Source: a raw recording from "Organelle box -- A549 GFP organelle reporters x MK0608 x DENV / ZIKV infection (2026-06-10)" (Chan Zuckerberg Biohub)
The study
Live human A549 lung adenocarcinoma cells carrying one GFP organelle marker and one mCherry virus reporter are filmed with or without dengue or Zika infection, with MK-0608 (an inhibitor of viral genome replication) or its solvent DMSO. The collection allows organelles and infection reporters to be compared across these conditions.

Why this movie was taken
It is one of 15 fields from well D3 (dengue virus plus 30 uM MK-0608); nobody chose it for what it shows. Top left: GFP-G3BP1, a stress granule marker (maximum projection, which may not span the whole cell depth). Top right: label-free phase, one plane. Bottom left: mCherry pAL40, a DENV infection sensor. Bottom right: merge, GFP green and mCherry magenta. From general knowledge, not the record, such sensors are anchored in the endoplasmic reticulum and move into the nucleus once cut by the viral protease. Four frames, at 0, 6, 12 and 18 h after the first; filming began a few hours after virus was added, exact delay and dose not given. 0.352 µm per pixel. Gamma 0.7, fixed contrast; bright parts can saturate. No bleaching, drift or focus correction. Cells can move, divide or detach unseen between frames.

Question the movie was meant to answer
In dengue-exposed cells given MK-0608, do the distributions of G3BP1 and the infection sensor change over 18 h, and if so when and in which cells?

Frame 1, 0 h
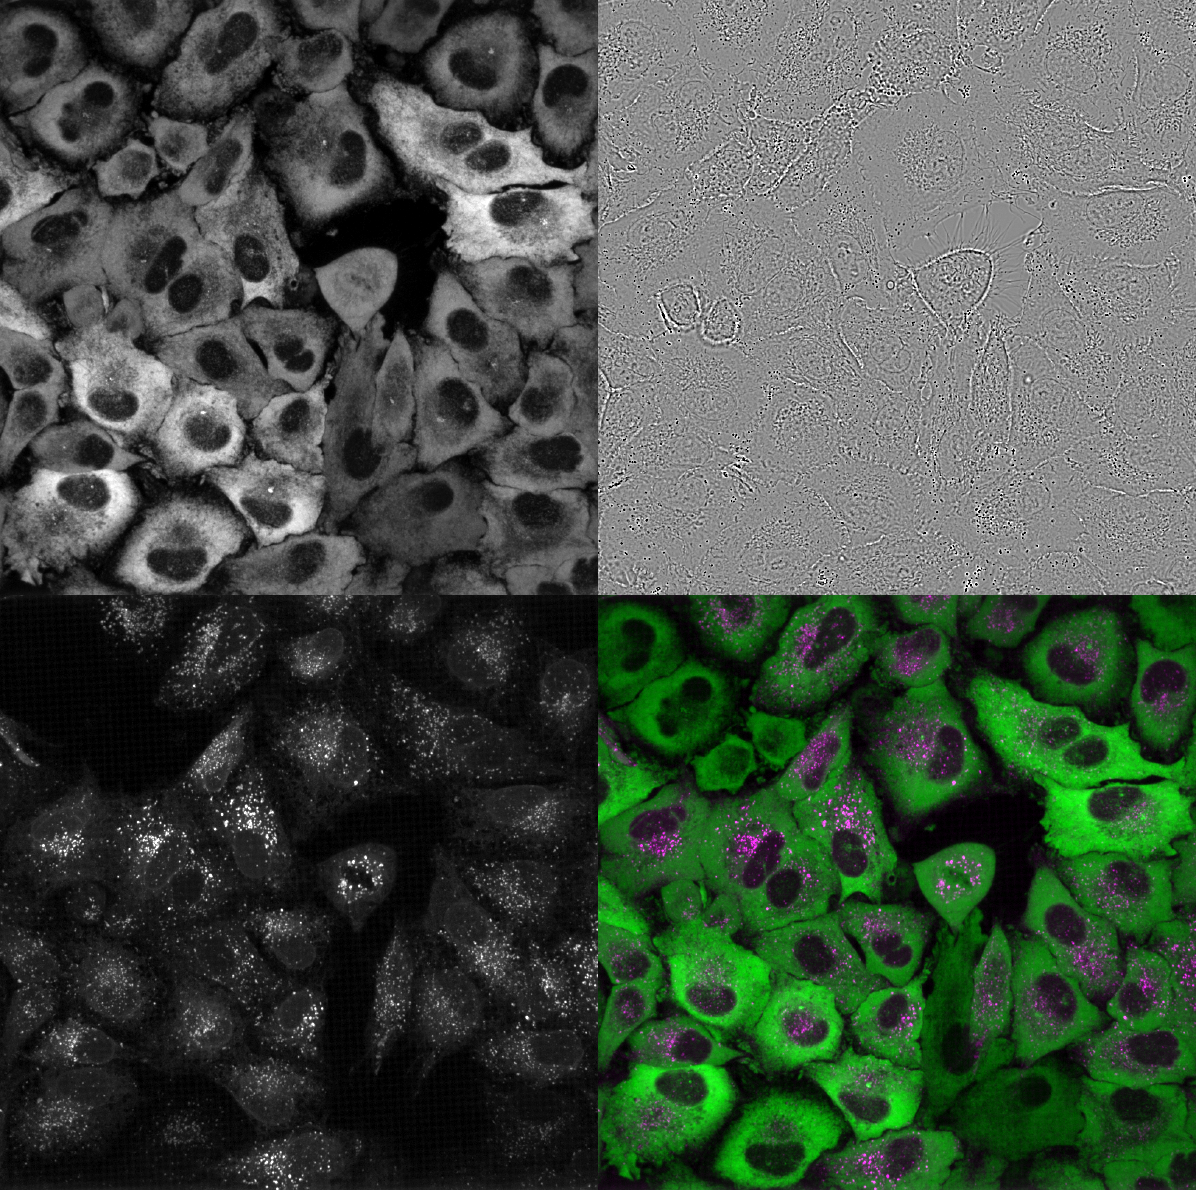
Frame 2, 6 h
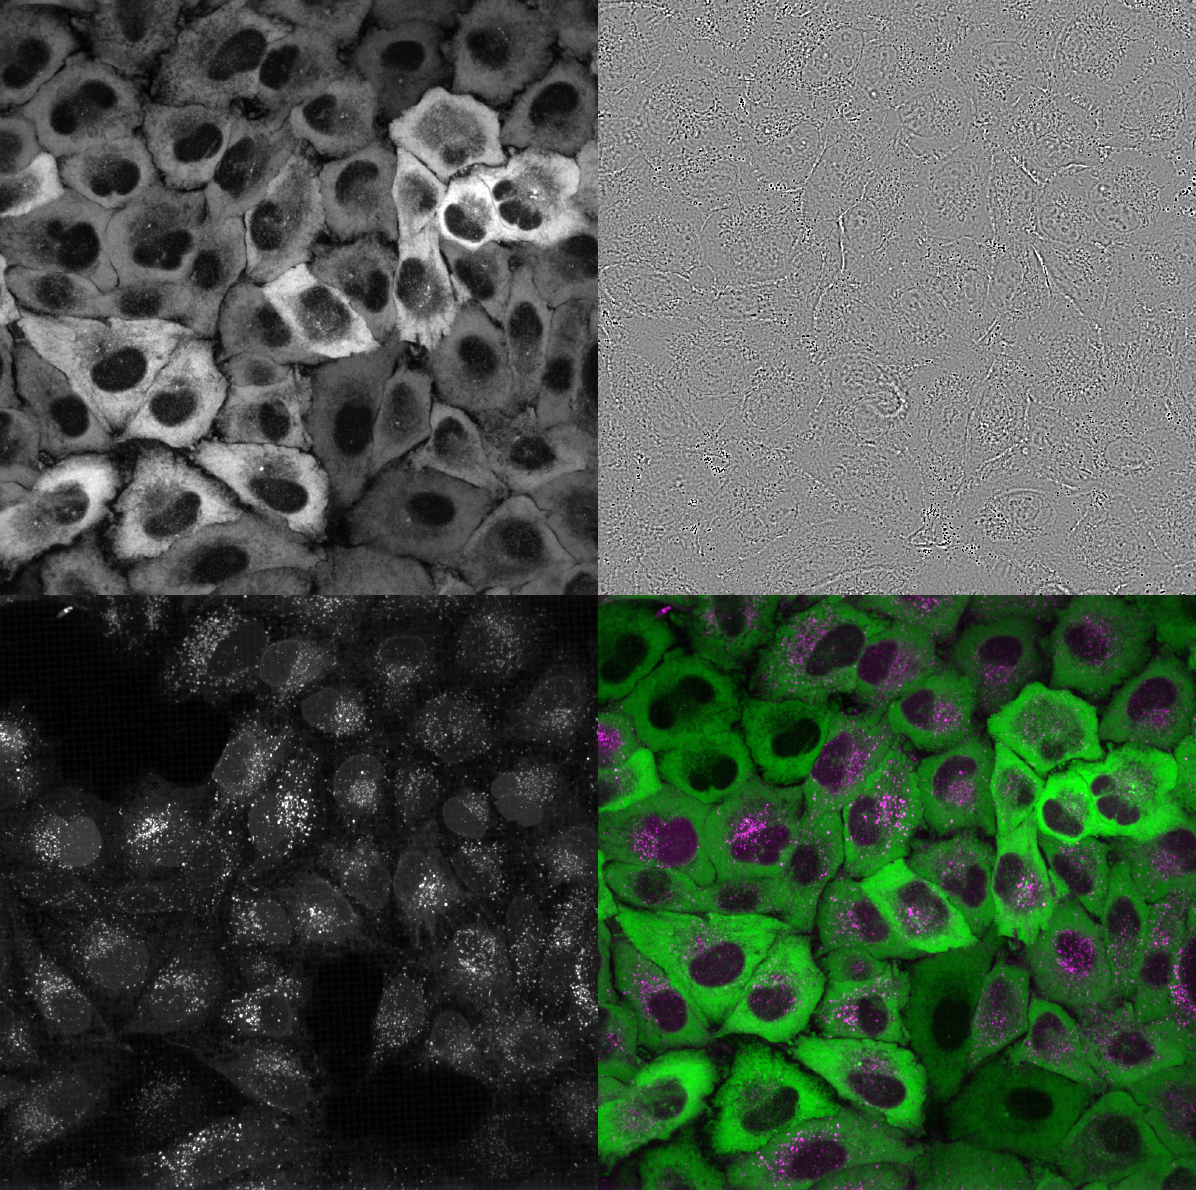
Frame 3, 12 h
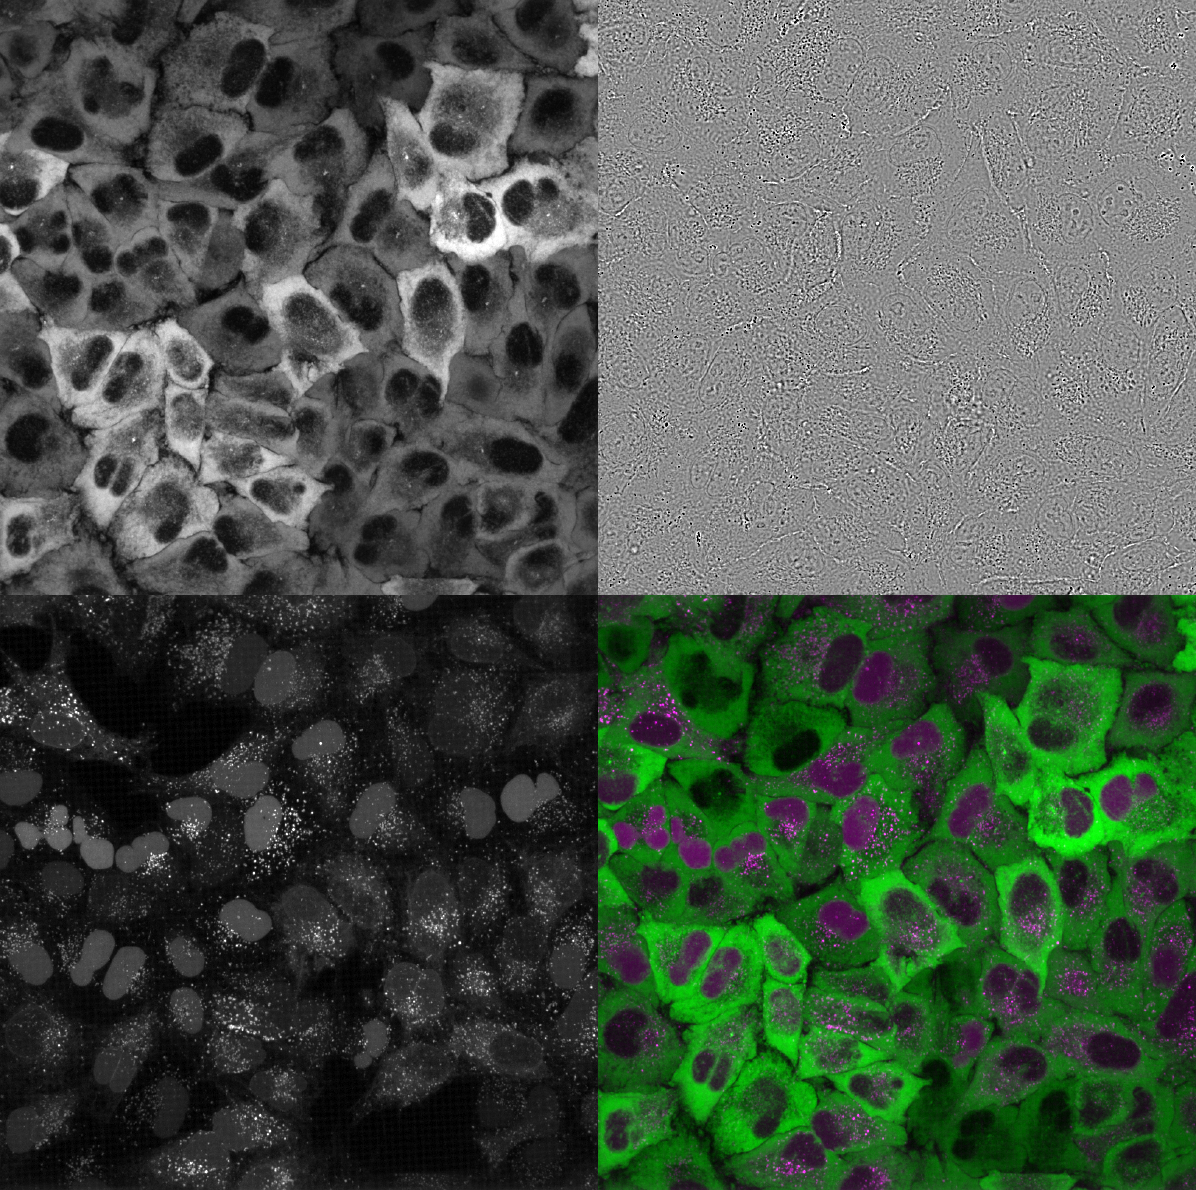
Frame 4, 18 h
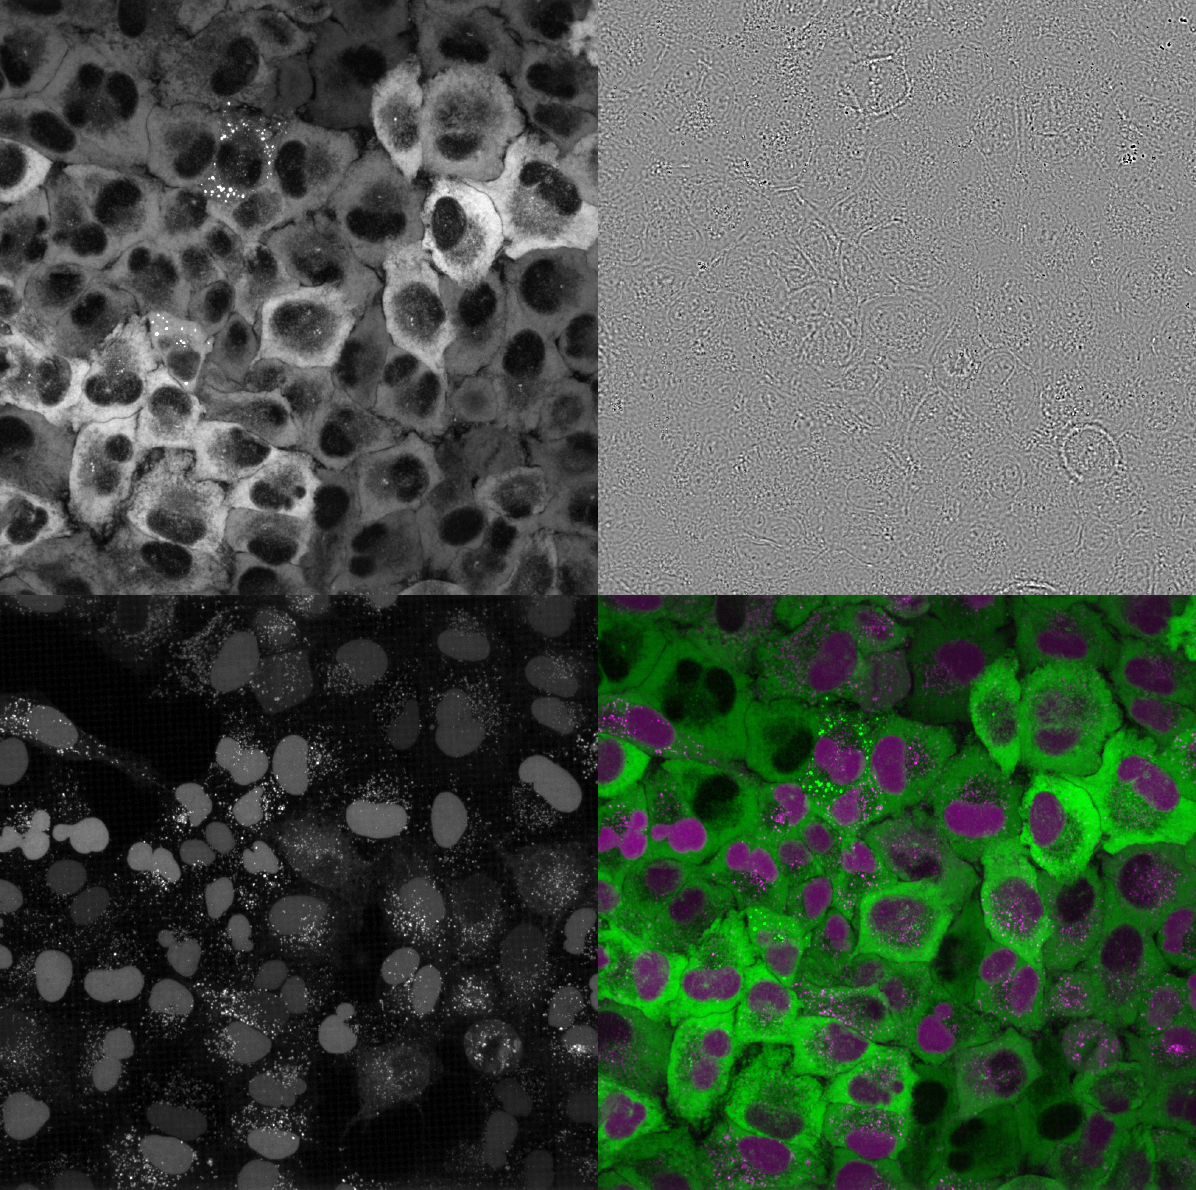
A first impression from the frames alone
A dengue-exposed, drug-treated cell assembles dozens of G3BP1 granules after its nucleus has filled with sensor. Frames: at 18 h one cell holds dozens of bright G3BP1 granules around a sensor-filled bilobed nucleus. The cell that is probably the same one at 12 h already had nuclear sensor and diffuse G3BP1. Knowledge: G3BP1 condenses when translation initiation stalls, and dengue is reported to suppress granules in Huh7 cells. Inference: in this A549 cell, suppression either fails or comes too late, perhaps because sensed double-stranded RNA stalls translation. The order (cleavage, then granules) rests on one cell tracked across a 6 h gap.

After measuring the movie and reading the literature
Rare dengue-exposed cells form stress-granule-like clumps
In each of four dengue-exposed fields, but neither of two uninfected ones, a rare lung cell formed many clumps of a stress-granule protein, usually after its nucleus had filled with the infection sensor, and an antiviral did not prevent it.

Tests that could not be run come first: no second granule marker, p-eIF2alpha, dsRNA or cycloheximide data exist, and frames are 6 h apart. What follows is therefore about G3BP1 clumps and timing, not cause.

The observation holds. In the dengue plus MK-0608 field, one cell near the top has 33 granule spots at 18 h against 3-4 at earlier times. Followed by its neighbours, its nucleus holds 0.161 sensor at 12 h, about twice the uninfected 90th percentile, while G3BP1 is still diffuse. A second, smaller granule cell in the same frame was missed. A maximum projection can stack spots from several depths and raise their number, but the same projection at three earlier times and in the uninfected fields does not produce such a cell; saturation limits brightness only. Red bleed-through is excluded for this cell, less firmly for the D3_2 giant cell.

The event repeats: at a strict threshold 4 of 4 dengue fields have one clear granule cell, and 0 of 2 uninfected fields do, where the largest cluster is 7 spots of perinuclear texture. About five weaker cells are seen by eye only. Two infected and two uninfected wells cannot separate virus from other well differences. One of the dengue fields had no drug, so the drug is not required. Sensor translocation also goes on with drug: 44-47% of nuclei exceed 0.12 at 18 h, against 69% in the one no-drug field and none in uninfected fields.

The order sensor-then-granules is better supported than one cell would allow: 3 of 4 readable granule cells were filled at 12 h and granular only at 18 h, and all three rank above the 90th percentile of sensor in their own fields. One giant D3_2 cell goes against it, with over 120 granules at 12 h and nuclear sensor inside the uninfected range, though slightly raised. Its granules seem gone at 18 h, with uncertain identity. Two C3_3 granule cells carry no detectable sensor and say nothing about order. Most sensor-filled cells lack granules: about 2 of 34 have them in the main field at 18 h. Whether viral suppression failed is untested.

Rare granules under dengue are known. PMC5225315 recounts few sporadically oscillating granules in Huh7, although its own staining saw none. In A549, DENV4 raises PKR-dependent eIF2alpha phosphorylation after 12 h, peaking at 24 h, which makes PKR a plausible trigger. RNase L bodies remain possible for small foci.

What is left is modest: sensor and G3BP1 read in the same live A549 cells, with the inhibitor present. Filming every few minutes with a second granule marker would settle duration, identity and order.

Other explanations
1) Late failure of viral suppression (first reader): the 3 of 4 order and high sensor levels favour lateness, but suppression was not measured and most sensor-filled cells lacked granules at the sampled times; about 25%. 2) RNase L-dependent bodies, small round G3BP1 foci in A549 given dsRNA (PMC7008361): could fit the small dots in C3_3 at (182,35); larger clumps in the main cell fit stress granules better, but size at this resolution cannot decide; about 15%. 3) Dying cells, other stress or overexpression: the granule cells look attached, the brightest-GFP cells are spared and two uninfected fields lack them, but viability was not tested; about 10%. Well-to-well differences other than virus cannot be excluded with so few wells. 4) Bleed-through, focus, projection or display: below 3% for the main cell. 5) Paracrine signalling: possible in the sensor-dark C3_3 cells, not testable.

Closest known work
Nearest opened: PMC5225315 (passages). It states that earlier work by the same group (Ruggieri 2012) found that dengue in Huh7 induces 'few sporadically oscillating' stress granules, while its own eIF3B staining found none, and arsenite granules were reduced in proportion to NS5. Same: rare granules under dengue. Differs: Huh7, no protease sensor in the same live cells, no MK-0608. PMC3873964 (Ruggieri 2012): tried, not in the open collection, known only through that citation. PMC10653888 (opened in passages): DENV4 in A549 gives PKR-dependent p-eIF2alpha after 12 h, peaking at 24 h, and asks for live imaging of the sequence; passages seen show no granule imaging. PMC9640912 (opened in passages): ER-anchored dengue protease reporter in live cells, translocation from about 8 h; no G3BP1 in passages seen. PMC7008361 (opened in passages): RNase L bodies in A549. PMC13497286 (opened in passages): live G3BP1 granules with SFV and MHV, not dengue. PMC8976915 (abstract only): bystander granule-like structures. Left as new: sensor level and granules in the same live A549 cells with the inhibitor present.

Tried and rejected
Absolute-contrast counting and loose relative thresholds picked up texture and edges, up to 91 'spots' in an uninfected field. At the middle threshold uninfected clusters still reach 14. The strict one leaves uninfected clusters of at most 7, but it misses the second D3_4 cell and the dim D3_2 cell and gives C3_3 at 12 h clusters of only 4-6, no larger than uninfected ones; those cells rest on inspection by eye. Excluded: a vesiculated shrunken D3_2 cell at 0-6 h (9 spots) and a single large GFP aggregate in C3_3 at 18 h. First nucleus segmentation counted red puncta; replaced by GFP-dark nuclei. My first draft said that the order was expected by chance; the sensor percentiles do not support that and it is withdrawn. Dissolution in the D3_2 giant cell is uncertain: its apparent nuclei differ in red at 18 h (0.026 and 0.118). No significance test was made, as cells were chosen after seeing them. D3_5, C3_0 and two uninfected fields were not opened.

